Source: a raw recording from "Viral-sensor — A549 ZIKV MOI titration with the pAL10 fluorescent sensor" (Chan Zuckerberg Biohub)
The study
Live A549 human lung adenocarcinoma cells carrying the fluorescent Zika-virus sensor pAL10 (GFP readout) were filmed on a Dragonfly confocal. One well was uninfected and others received Zika virus at MOI 0.2, 1 or 5, with 16 fields per well. From general knowledge, not the record: such flavivirus sensors are anchored in the endoplasmic reticulum and move into the nucleus once the viral protease cuts them.

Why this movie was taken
It is one field of the MOI 5 well (04), part of a viral-sensor timelapse collection; it was not chosen for what it shows. Left: sensor fluorescence (white), a projection that may not span the whole cell depth, gamma 0.7, fixed contrast; the brightest parts can saturate. Right: one plane of label-free phase, same field. 0.412 µm per pixel; 100 frames, 30 min apart, 0 to 49.5 h after the first frame. Time since infection is not recorded. No correction for bleaching, drift or focus. Fields of one well can overlap, so they are not independent replicates.

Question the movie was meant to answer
Do the sensor's brightness and location, and the cells' shape and number, change over time at this virus dose, and if so when and in which cells?

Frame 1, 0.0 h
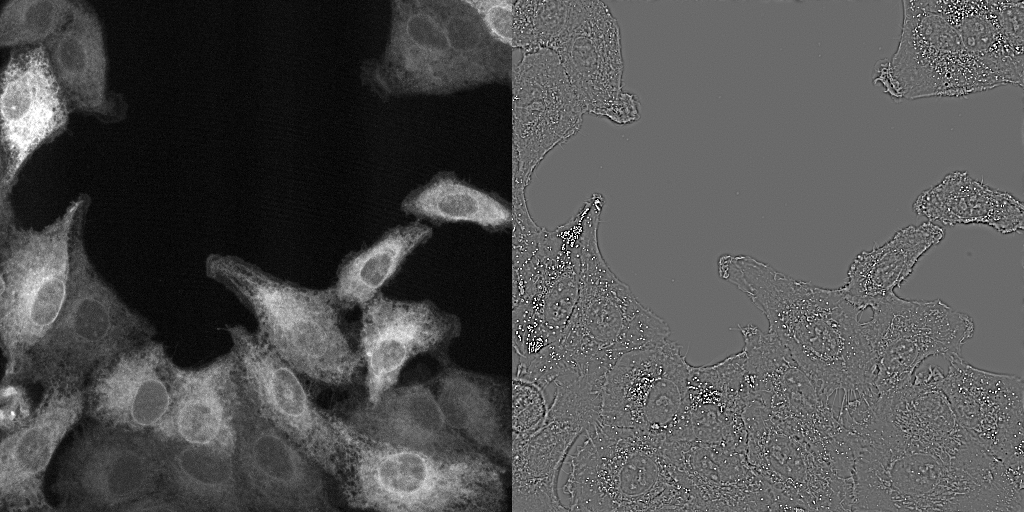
These A549 lung epithelial cells carry a GFP sensor of Zika protease activity. Flavivirus genomes are translated at the endoplasmic reticulum (ER) into one polyprotein, which the viral NS2B-NS3 protease helps cut. Sensors of this type are held on the ER membrane until that protease releases the GFP part, which then enters the nucleus. A shift from ER to nucleus would therefore report active viral protease inside a given cell, and the phase image shows what happens to that cell afterwards.

At this first time point the sensor looks mostly uncut. It fills a lacy cytoplasmic network and outlines the nuclear envelope, which is continuous with the ER, while most nuclei stay dimmer than the cytoplasm around them. The weak nuclear signal could be ER above or below the nucleus in the projection, or a little free GFP. Brightness differs severalfold between neighbours, probably from uneven sensor expression, so each cell is best judged against its own start. The cells are spread and attached, with ruffled protrusions reaching into a large cell-free gap; only a compact bright body at the left edge looks rounded, perhaps a dying cell. Virus may already be inside, but nothing here shows widespread protease activity or cell damage.

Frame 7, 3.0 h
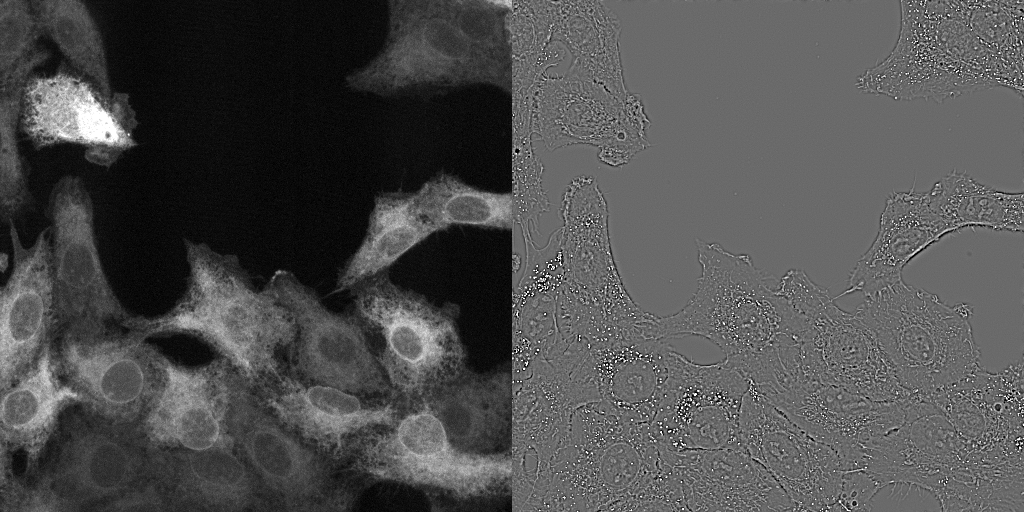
The cells spend these three hours crawling and remaking contacts, with no clear sign that viral protease is releasing the sensor. GFP still marks the ER network and nuclear rims, and most nuclei stay dimmer than nearby cytoplasm. The lower-right cell's nucleus nearly matches its surroundings, but its rim persists, so overlying ER could explain it.

Motility looks healthy. One cell at the left stretches into the gap and its nucleus follows. The central cell shortens its long protrusion and sends out another, which reaches that neighbour by about 2.5 h. Two cells at the right join early, while the tether behind them thins into a tail, probably as actomyosin pulls against old adhesions.

The brightest cell, at the upper left, also advances, and its signal concentrates ahead of the nucleus, saturating by 3.0 h beside a small vacuole. Because this patch is cytoplasmic, it does not indicate cleavage. Crowded ER in a thickening cell is likely; early virus-driven ER remodelling is possible but unproven.

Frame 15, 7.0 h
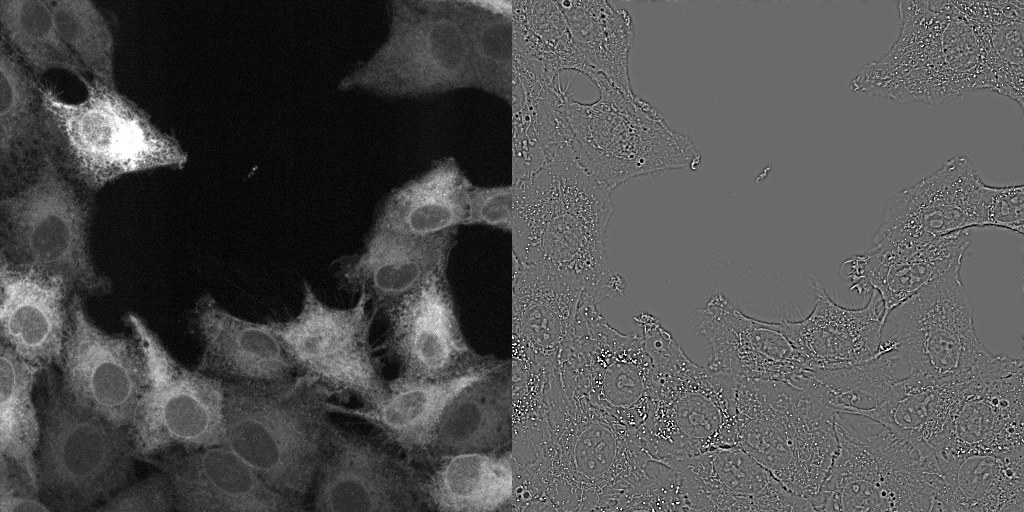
A dim cell beside the central one divides over this interval, so at least this cell is still completing its cycle. Flat at 3.0 h, it has contracted by 3.5 h and lost its clear nuclear outline. Dark, irregular patches inside it are probably condensed chromosomes excluding ER. Two compact, separate daughters are present by 4.0 h, then respread; by 7.0 h one has joined the right-hand group and the other lies at the gap edge. Both have dark nuclei with a rim, so the sensor has returned to ER and re-formed envelopes without obvious free nuclear GFP.

The central cell stretches until about 5.5 h, then loses its left tether and recoils to the right by 6.5 h, leaving a fan of membrane retraction fibres that has mostly faded by 7.0 h. Actomyosin pulling against old adhesions would explain this.

The brightest cell elongates and keeps its saturated patch beside a rimmed, dimmer nucleus, still giving no evidence of cleavage. Infection cannot be excluded.

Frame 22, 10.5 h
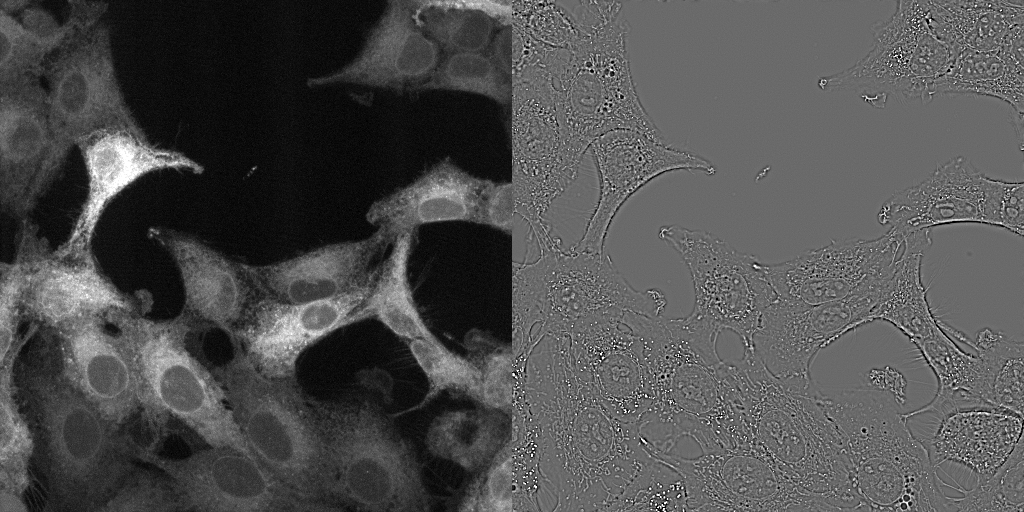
The central cell divides, so these A549 cells still cycle while keeping the sensor on the ER, with no clear protease release yet. The cell has lost its clear nuclear outline by 7.0 h, draws into an angular body on retraction fibres by 8.0 h, and is two small round daughters by 8.5 h. They respread beneath the brighter neighbour that slides over their place, and by 10.0 h both daughters, each with a rimmed nucleus, are drawn out along a strand under tension between the right-hand cells.

In the upper-right group another cell rounds into two lobes on retraction fibres by 8.0 h, and the re-spread daughters have dark, rimmed nuclei by 10.5 h. At the lower right a third cell has rounded, with a dark, irregular centre; mitotic chromosomes excluding ER are likely, though early injury could also round it.

The brighter neighbour gains perinuclear puncta, whose identity is unknown, but its nucleus stays rimmed and dimmer than the cytoplasm. The brightest cell stretches toward the cells below and its saturated patch disperses, which favours crowded ER over a stable viral compartment without excluding infection.

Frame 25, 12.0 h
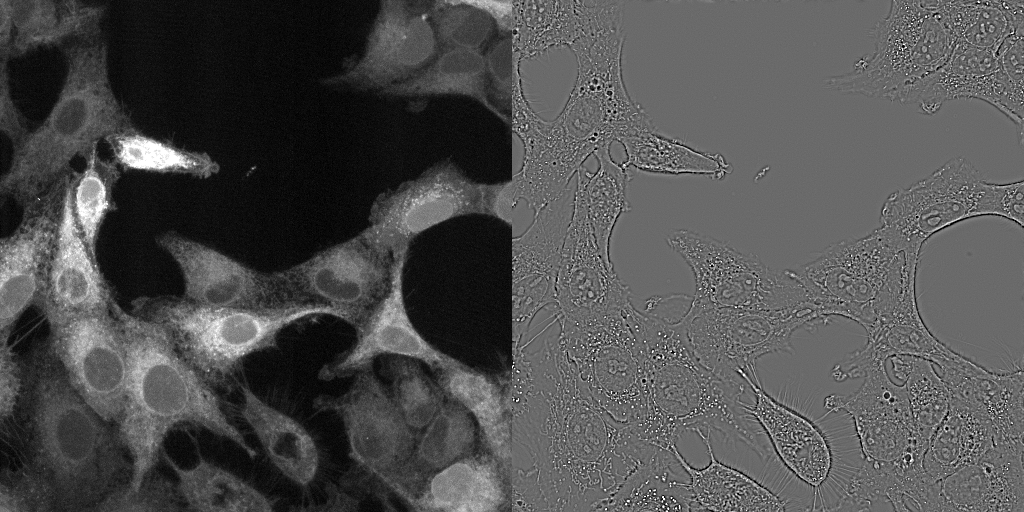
The brightest cell divides, so high sensor signal here does not mean it has stopped cycling. At 10.5 h it is stretched with a rimmed nucleus; by 11.0 h it has contracted around dark, irregular gaps, probably condensed chromosomes excluding ER, while keeping its two thin tethers. Two daughters separate by 11.5 h, one along each tether, and elongate by 12.0 h. In other cells, retraction fibres can orient the spindle and guide respreading this way.

Where the lower-right cell had rounded, two small rimmed nuclei now lie side by side, favouring mitosis over injury. Two more cells at the bottom contract abruptly by 12.0 h, leaving retraction fibres; the dark centre in one suggests mitotic entry.

Most nuclei remain dimmer than their cytoplasm. In the right-hand cell at the gap edge, however, nuclear signal climbs from about 0.7 of the surrounding cytoplasm at 10.5 h to match it by 12.0 h, and a lower-right nucleus also looks bright. They are candidates for early cleavage, although overlying ER or cell thickness could contribute.

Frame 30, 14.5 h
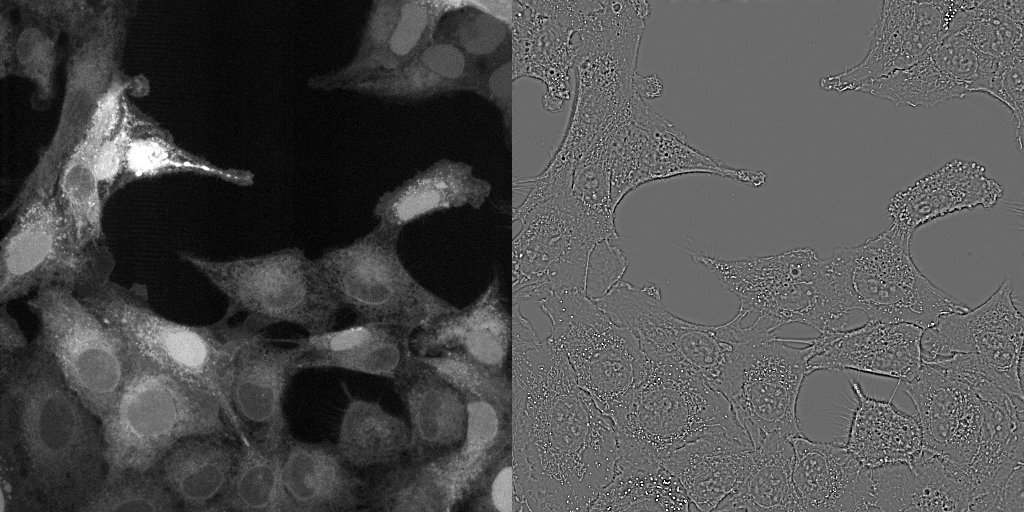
Several cells now appear to be releasing the sensor, the first convincing sign of viral protease activity here. In the central cell's brighter neighbour, the nucleus has about 0.8 times the signal of the surrounding cytoplasm at 12.0 h, 1.3 times at 13.5 h and 1.75 times at 14.5 h, with no distinct rim left and a punctate cytoplasm. Because this cell stays spread, overlying ER is a poor explanation; cleaved GFP entering the nucleus fits better. A dengue sensor of the same design showed nuclear signal from about 8 h after infection (PMC9640912).

Nuclei also stand out in the left-edge cell, some upper-right cells and both earlier right-hand candidates, supporting cleavage there. One of the central cell's two daughters has a small bright nucleus by 14.0 h. The brightest cell's daughters have bright nuclei too, but saturation makes them harder to judge. Neighbours keep dark, rimmed nuclei, so the response is asynchronous, probably reflecting differences in infection timing or viral translation.

The two contracted bottom cells give way to small, respreading cells with rimmed nuclei, consistent with division. The right-hand candidate loses its outer tether and shortens, but still ruffles; this could be ordinary retraction rather than virus-induced damage.

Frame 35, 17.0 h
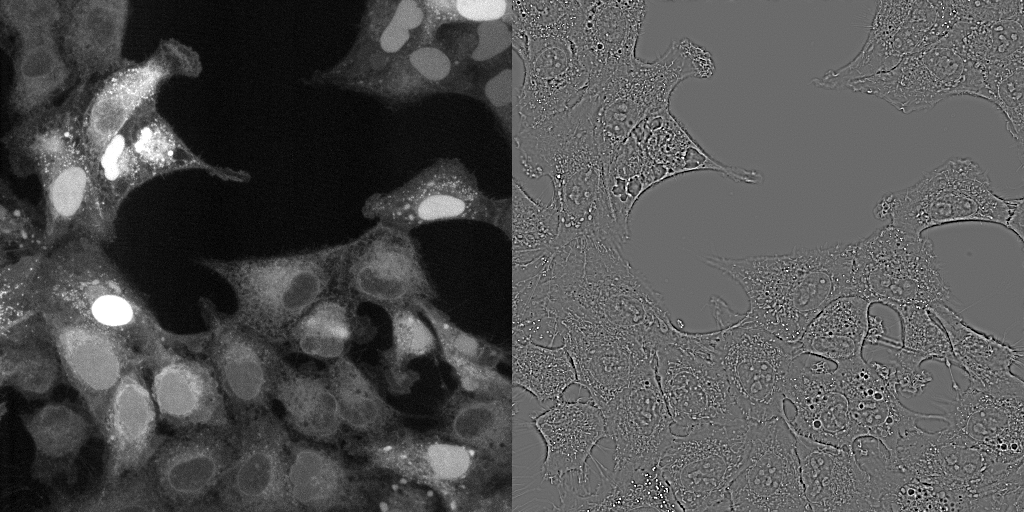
Viral protease release is deepening in cells that had already started it. The central cell's brighter neighbour gains nuclear GFP steadily until its nucleus saturates by 16.5 h, while its lacy ER gives way to puncta. The left-edge cell, the right-hand gap cell and a lower-right cell show the same pairing. Free GFP probably accumulates as new sensor is cut; the puncta could be remodelled ER or sensor in lysosomes, and since uninfected cells in this experiment also gain them, they are not evidence of cleavage alone.

These cells stay spread and motile, so cleavage precedes obvious collapse. The brightest cell's two daughters, however, press together until their border is hard to see. One has a saturated, increasingly lobed nucleus; in the gap-side sister a smooth saturated body gives way to bright granules by 16.5 h, and large vacuoles open by 16.5–17.0 h. Zika can cause ER-derived vacuoles (PMC6971992), but vacuoles also appear at the lower right in cells without clear nuclear GFP.

Division continues: a lower-left cell rounds at 15.5 h and separates by 16.0 h. By 17.0 h its daughters' nuclei slightly outshine their cytoplasm, suggesting early cleavage. A dim cell at the far left also appears to divide.

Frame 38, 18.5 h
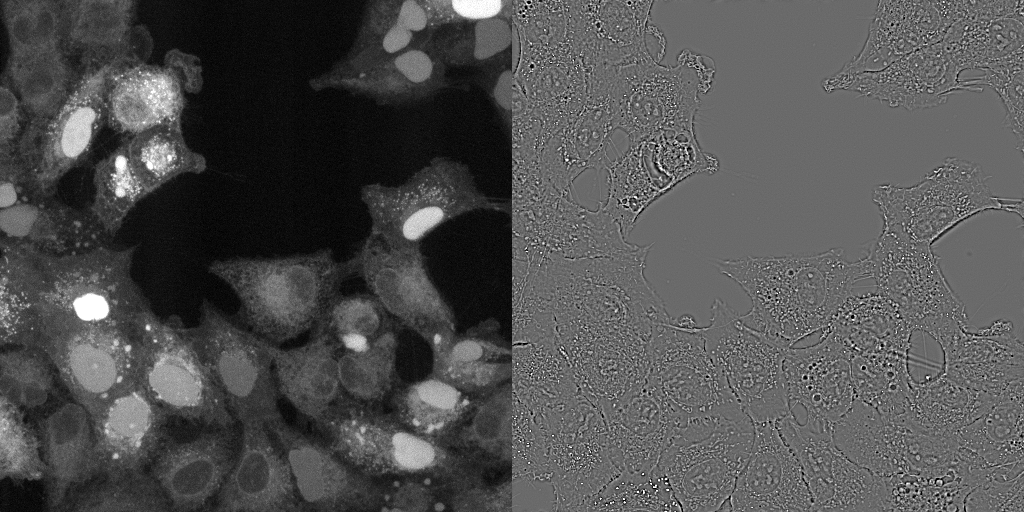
Viral protease release is reaching more cells while the most damaged pair deteriorates. The lower-left nuclei now stand out more clearly, and two neighbours along the lower centre have nuclei brighter than their cytoplasm with little rim left, so cleavage probably began there recently. Nearby cells keep dark, rimmed nuclei.

In the brightest cell's gap-side daughter, the long tether retracts to a fibre by 17.5 h and a dark space encircles the granular body, probably as vacuoles merge or where the two sisters fold around each other. The other daughter's bright nucleus narrows into a dumbbell by 18.5 h, probably squeezed by that space. A bright left-hand neighbour that has crawled up past them rounds and fills with puncta, yet its nucleus stays rimmed and dimmer, so puncta alone do not report cleavage.

In the central group a small, saturated nucleus lies against a granular, rimmed-nucleus cell. It probably belongs to the central cell's protease-positive daughter, now squeezed between neighbours, because a bright nucleus was already there at 14.0–16.5 h. The central cell's neighbour stays spread, though its saturated nucleus becomes smaller and more angular, perhaps early stress.

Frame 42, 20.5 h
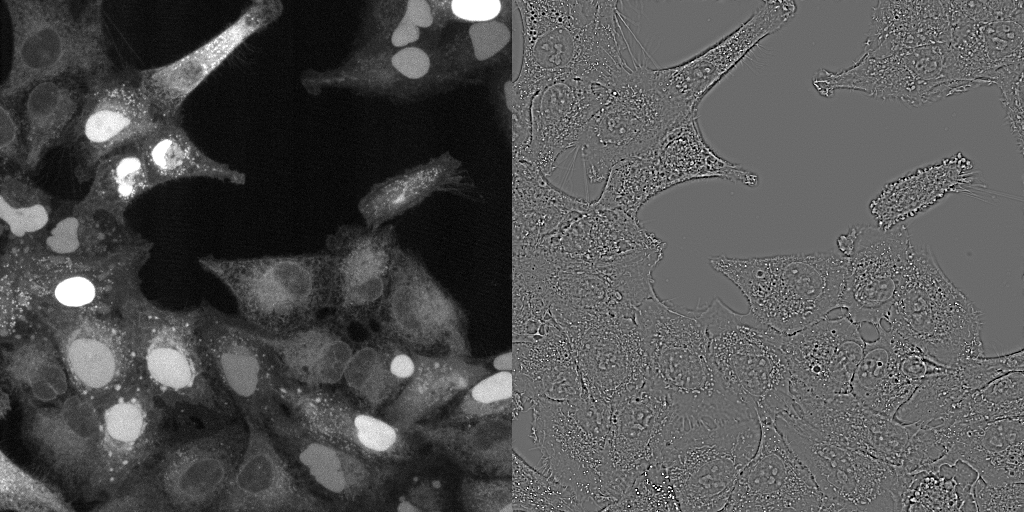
A protease-positive cell contracts abruptly here, which could be injury or a temporary loss of grip. The right-hand gap cell still holds saturated nuclear GFP at 20.0 h, although it is narrowing and pulling off its lower neighbour. By 20.5 h it is a rough, narrow body on retraction fibres, its nuclear signal reduced to a faint streak while cytoplasmic puncta remain. Lysis could let soluble GFP escape while membrane-held sensor stays, but a contracting cell that lifts its nucleus out of the imaged depth would look the same, so death is not established.

Other cleaving cells persist, and two lower-left nuclei brighten further. The central cell's neighbour regains a smooth, oval saturated nucleus, which weakens my stress reading. The vacuolated sisters also recover some form: in the gap-side one the ringing space closes, the granules give way to a bright crescent like a nucleus bent around a vacuole, and a new protrusion extends, so its earlier changes were not terminal breakdown. Its sister keeps a lobed bright nucleus. The bright left-hand neighbour stretches into the gap with its nucleus still rimmed and dimmer, so it remains motile without evident cleavage.

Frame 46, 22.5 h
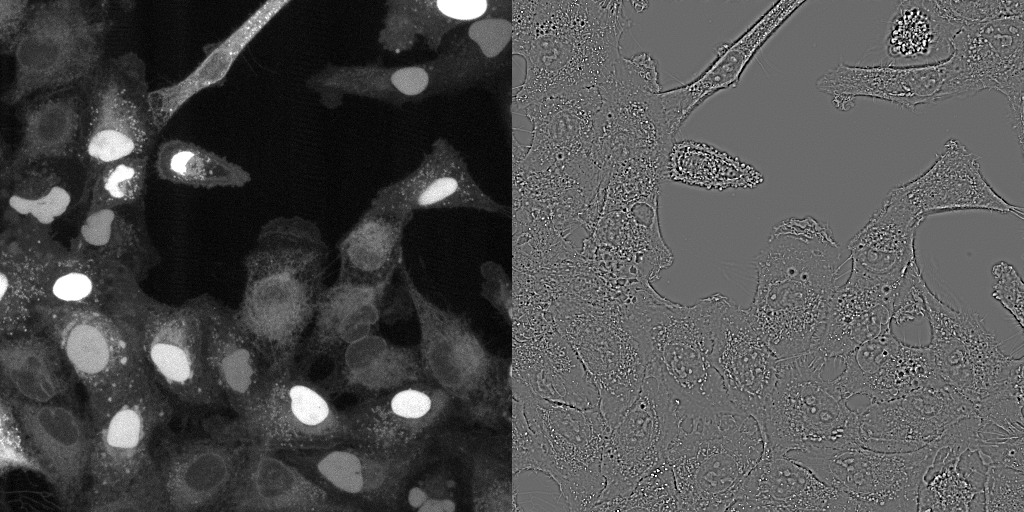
The right-hand gap cell survives its contraction: by 21.0 h its bright nucleus is back, and by 22.5 h it has respread with a saturated oval nucleus and punctate cytoplasm. It had probably lifted most of its nucleus out of the imaged depth. The compact bright nucleus that lay in the central group moves to the lower right and likewise broadens into an oval by 21.5 h, probably as that cell flattens.

A stronger death candidate is in the upper-right group. A bright, lobed nucleus persists to 21.5 h, then fragments and fades as a coarse, granular rounded body appears at 22.0 h and separates by 22.5 h. Lysis would fit, but so would lifting out of depth.

The brightest cell's two vacuolated daughters now part, so their earlier fusion of outlines was close contact rather than engulfment; the gap-side daughter shrinks and detaches, with a saturated nucleus beside its granules, while the other stays among the left-hand cells. The central group crawls and ruffles with rimmed, dimmer nuclei, still without clear cleavage.

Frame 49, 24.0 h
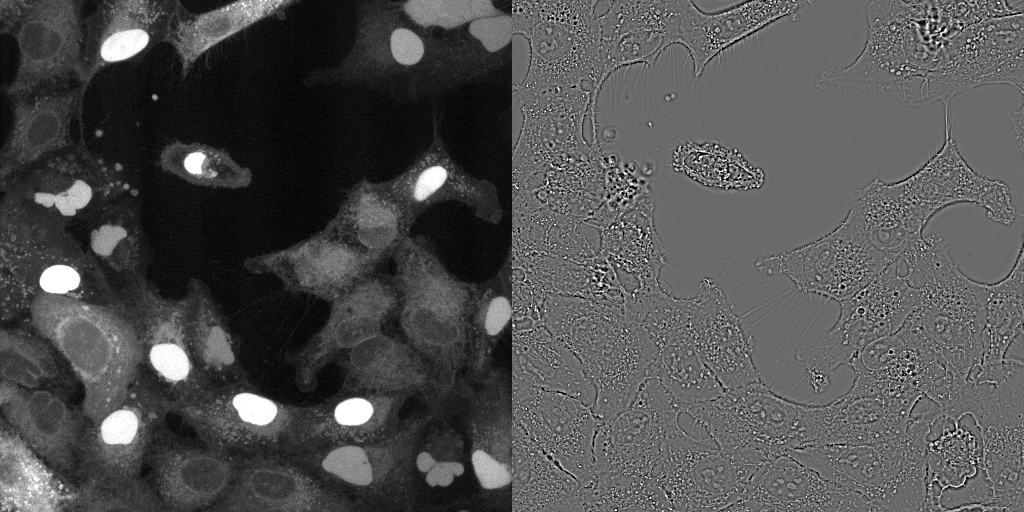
Protease-positive cells now diverge in fate. The brightest cell's daughter left among the left-hand cells gives the clearest death so far: it breaks into many round, GFP-filled bodies by 23.0 h, dims, and leaves a granular clump with a few drifting spheres by 24.0 h. Apoptotic-type fragmentation fits, though the pathway is unknown. The upper-right body, now irregular debris over spread cells, makes death likelier there too.

Two protease-positive cells abruptly redistribute their GFP between 23.5 and 24.0 h. In a lower-left cell the nucleus loses its excess signal while the cytoplasm brightens, yet the cell stays flat with a nuclear rim; at the upper-right edge a saturated nucleus disappears into an evenly bright cell. Nuclear pores opening at entry into mitosis would let soluble GFP escape this way, and neither cell is breaking up; a damaged envelope remains possible.

The right-hand gap cell narrows, then respreads with a bright nucleus. The central group pulls away from its lower neighbours, leaving retraction fibres, and regroups. Its mostly rimmed, dimmer nuclei still give no clear evidence of cleavage.

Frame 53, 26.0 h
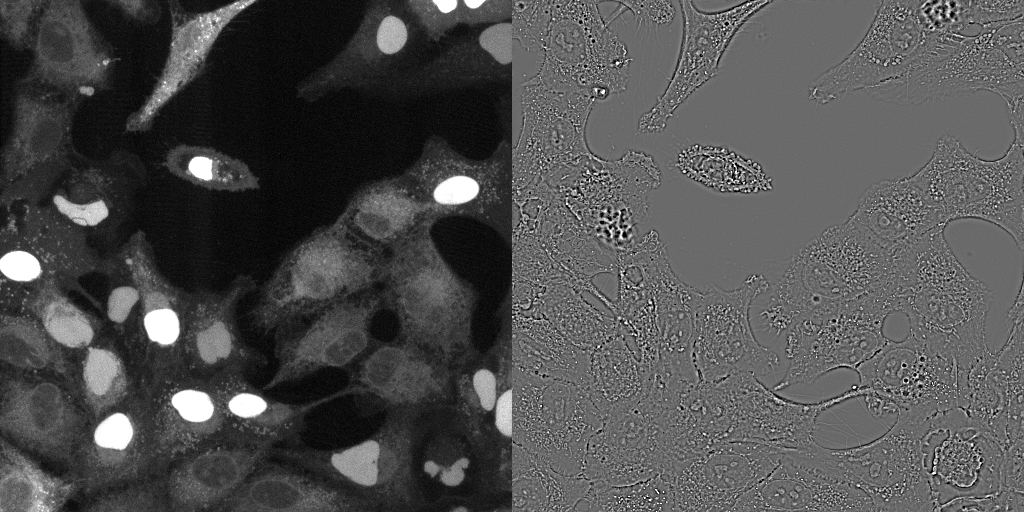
Protease release does not stop these A549 cells from dividing. The lower-left cell that redistributed its GFP contracts by 24.5 h around a dark centre, becomes two knobbly lobes on retraction fibres by 25.0 h, and is two respreading daughters by 25.5 h. The upper-right edge cell also divides: its evenly spread GFP collects into two saturated nuclei by 25.5 h. Free GFP is probably re-imported once the daughters' envelopes re-form, and fresh cleavage may add to it. By 26.0 h both lower-left nuclei clearly outshine their cytoplasm, and one is drawn to a point toward its sister, so the two may not have separated cleanly.

Other positive cells stay attached and motile. The right-hand gap cell loses its upper tether and broadens, while one along the lower centre pulls leftward, opening a gap and drawing out a thin tether. The bright uncut cell that came from the left-hand group stretches into the gap with cytoplasmic puncta but no clearly bright nucleus.

The central group respreads, its nuclei still mostly dimmer than the cytoplasm, so cleavage remains uneven across neighbours.

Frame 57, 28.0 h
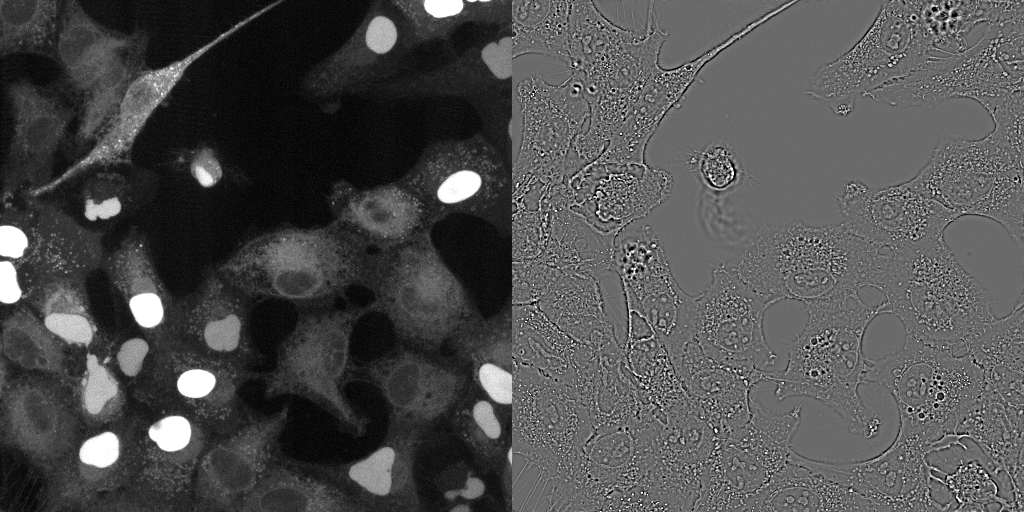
Several protease-positive cells now deform while others keep crawling, so sensor release does not predict the moment of collapse. The isolated cell in the gap, one of the brightest cell's two daughters, stays spread with a saturated nucleus until 27.5 h, then by 28.0 h shrinks to a small ball on retraction fibres. Its nucleus dims and wispy material appears beside it; death with leakage is possible, but contraction out of the imaged depth can look the same.

Two other positive cells, at the left and lower right, show clear spaces around a granular centre and increasingly lobed nuclei. Swelling vacuoles probably squeeze those nuclei; Zika-induced vacuolation is one candidate cause (PMC6971992). The two sister nuclei of the lower-left division at 24–25.5 h are joined by a thin GFP-filled strand from 26.5 h, and one becomes angular. Chromatin that failed to separate, holding a nuclear bridge between the daughters, would explain this.

The lower-centre cell's tether snaps by 27.5 h. The bright uncut cell stretches onto the left-hand cells with its nucleus still dimmer, and the central group remains without clear cleavage.

